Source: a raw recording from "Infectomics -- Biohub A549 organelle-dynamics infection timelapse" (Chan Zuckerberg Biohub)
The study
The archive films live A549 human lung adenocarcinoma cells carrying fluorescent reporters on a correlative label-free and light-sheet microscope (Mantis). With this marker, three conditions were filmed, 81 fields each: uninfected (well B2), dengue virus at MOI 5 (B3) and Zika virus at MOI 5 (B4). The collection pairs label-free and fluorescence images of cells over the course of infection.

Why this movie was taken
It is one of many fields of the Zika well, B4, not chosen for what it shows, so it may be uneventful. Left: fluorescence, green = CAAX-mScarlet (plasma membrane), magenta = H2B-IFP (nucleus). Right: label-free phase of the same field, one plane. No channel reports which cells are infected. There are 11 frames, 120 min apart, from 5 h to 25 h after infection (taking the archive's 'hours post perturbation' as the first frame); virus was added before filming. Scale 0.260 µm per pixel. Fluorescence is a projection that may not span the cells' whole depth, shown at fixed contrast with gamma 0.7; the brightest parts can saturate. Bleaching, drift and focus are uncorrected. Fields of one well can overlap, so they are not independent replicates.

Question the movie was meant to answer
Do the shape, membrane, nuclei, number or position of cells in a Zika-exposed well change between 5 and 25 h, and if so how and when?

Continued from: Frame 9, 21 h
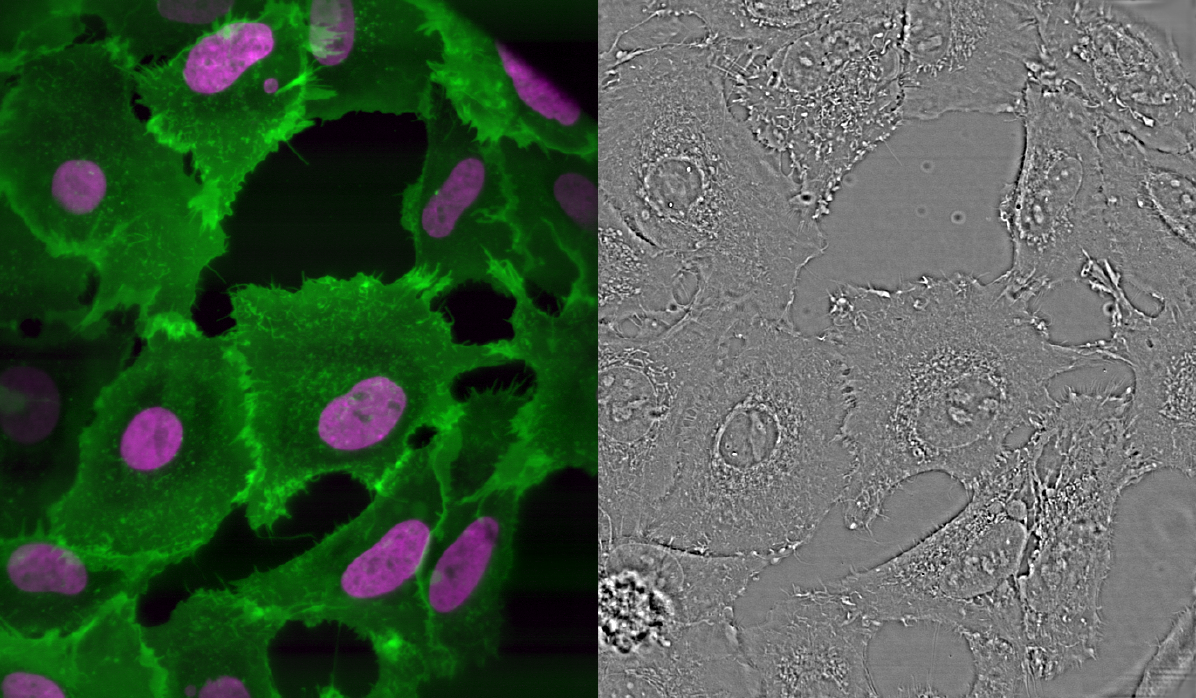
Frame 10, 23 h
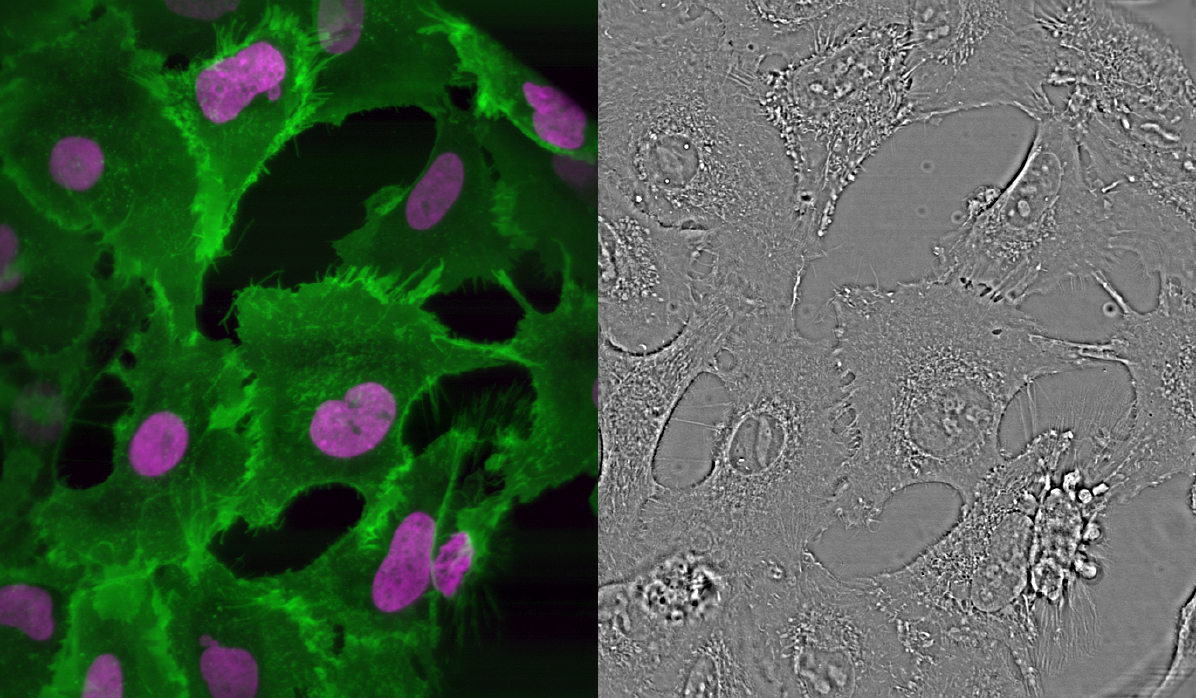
The main change is that the right-hand cell of the lower touching pair has abruptly contracted. It has pulled in its flat margin, leaving radiating fibres, and in phase its body is now a thick, rough mound studded with rounded blebs. Its nucleus has shrunk and its H2B is coarser and more compact, though not fragmented. Actomyosin contraction probably drives both rounding and blebbing. Early apoptosis is a serious possibility, but prophase with mitotic rounding could also condense chromatin; the next frame may separate them. Without an infection marker, neither implicates Zika.

Its partner remains spread. The central cell's nucleus has acquired a deep cleft without condensing, probably from local mechanical squeezing. The upper-right cell has advanced a lamella to the central cell, while contacts have opened a hole in the left group and closed the one beneath the lower pair.

The upper cell's H2B spot now adjoins its nucleus, so the micronucleus reading is less secure. The lower-left phase mass has shifted without matching H2B, consistent with debris above the layer.

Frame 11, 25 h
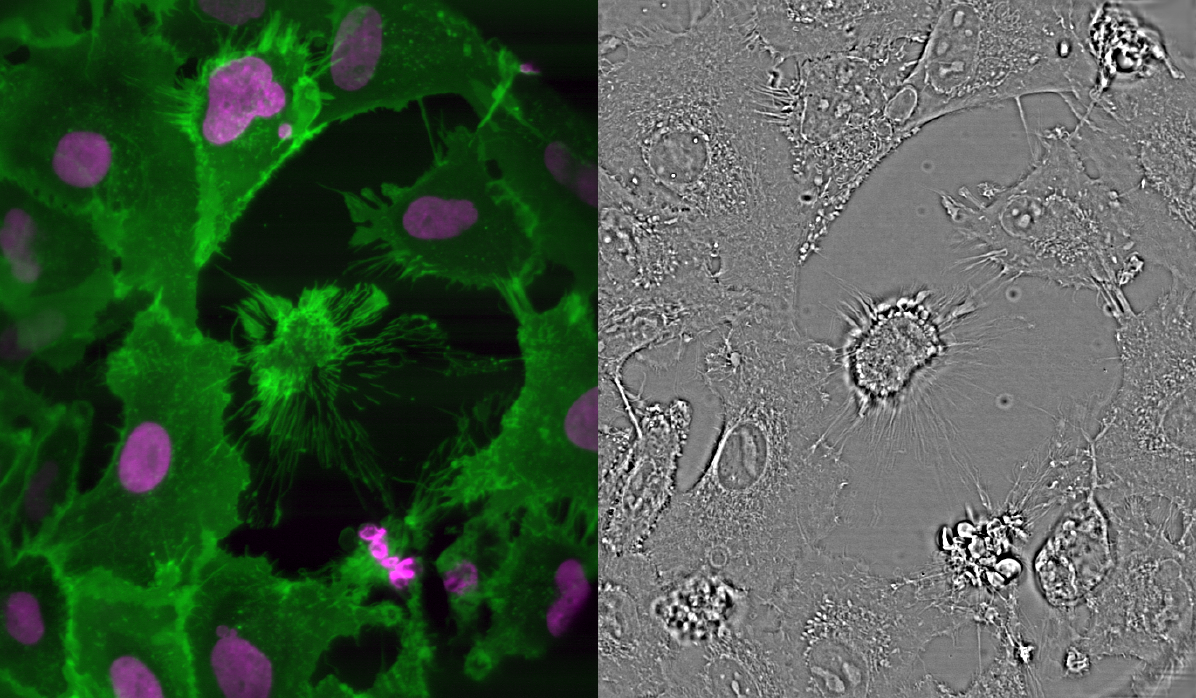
Both cells of the lower pair have now collapsed, and one gives the movie's first clear death. Its H2B has broken into a chain of very bright beads and rings beneath clustered phase blebs, the pattern of apoptotic chromatin collapse, probably driven by caspases and their nucleases. By position this is the partner that was still spread at 23 h, since the beads lie within about 4 µm of its former nucleus. The cell that had already contracted is probably the rounded, rough body beside it, whose nucleus has shrunk further to a small, dim, uneven remnant. It has not produced daughters, so death now looks likelier than mitosis there too, though a swap of position cannot be excluded.

The central cell has abruptly rounded, trading its broad contacts for long retraction fibres and opening a wide gap. No H2B shows in it; its nucleus may lie above the projection, so mitosis and early death both remain possible. At the upper-right field edge, the cell whose large nucleus was intact at 23 h has collapsed into a rough mass with a scrap of bright H2B, probably dying. In the left group another cell has drawn its spread body into a narrow, granular spindle with a dim nucleus.

The upper cell's H2B spot is separate again, favouring a micronucleus. Many neighbours remain spread with intact nuclei. Late clustered damage fits Zika cytopathology, but attribution needs infection labelling.

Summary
A549 cells form a loose, motile epithelial sheet, in which actin-driven lamellipodia and filopodia probe open space, adhesions hold what they gain, and actomyosin tension pulls other edges back into fibres. From 5 to 13 h the cells spread, made and lost contacts, and formed ruffled tufts that mostly flattened again. A faintly labelled cell with a lobed nucleus at 5 h had probably become two by 7 h. At 15 h one lower-left cell rounded, and by 17 h two smaller, smooth nuclei in flat cells lay at its site, so it probably divided; the rough phase mass that entered at 19 h is likelier dead material from elsewhere. The central cell's bleb-like margin at 15 h also recovered, and by 21 h it was broadly spread and joined to its left neighbour. The pattern then changed. At 23 h one cell of the lower pair contracted and blebbed. By 25 h its partner's H2B had probably collapsed into bright beads, indicating apoptosis, while its own nucleus was a dim remnant. A cell at the upper-right edge had collapsed, and the central cell had rounded onto long retraction fibres, while many neighbours stayed spread with intact nuclei.

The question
Partly answered. Shape, contacts and position changed throughout (5–21 h), but mostly reversibly, as expected of motile A549 cells. The early rounding resembles division in uninfected wells; clear damage came late, with contraction at 23 h, then fragmented chromatin, lost contacts and a reopened gap at 25 h. CAAX showed spreading and withdrawal, without obvious widespread vacuolation in phase. Net cell number cannot be judged, because cells crossed the field edge and neither probable division was caught directly. Two uninfected fields showed rounding that resolved into flat daughters, and no comparable late clusters of dead cells were evident; two other Zika-well fields showed blebbed, collapsed cells from about 19–21 h. That agrees with a Zika effect, but few, possibly overlapping fields and no infection marker cannot prove it. Susceptibility also varies: in other work at a much lower virus dose, wild-type A549 cells did not lose confluency to Zika over six days, whereas RIG-I-deficient cells died [PMC7349056].

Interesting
First, rounding and death clustered late, and both cells of a touching pair collapsed within about four hours. Moderately sure of the clustering, unsure of its cause; it could mean synchronous infection, signals from dying neighbours or imaging stress. Blind scoring of all B2 and B4 fields, with caspase-3 and viral envelope or NS3 staining, would test this.

Second, the upper cell's nucleus carried a small H2B bud from 9 to 17 h, which was separate at 19, 21 and 25 h and touched the nucleus at 23 h; that nucleus was strongly lobed by 25 h. A micronucleus is fairly likely, though a thin link could be missed. Similar buds occur elsewhere in this field, so chromosomal instability of the line or weak lamina may suffice. Three-dimensional imaging with lamin B1 and cGAS would test this, compared with uninfected cells.

Third, granular phase material rings several nuclei. It is already present at 5–7 h and looks similar around uninfected nuclei, so it is more probably ordinary organelles than Zika-remodelled ER. In other work, Zika replication vesicles in A549 cells gather on one side of the nucleus as infection progresses [PMC13288479], so a one-sided cluster would be the more telling sign. ER, lysosome and double-stranded RNA labels would distinguish these.

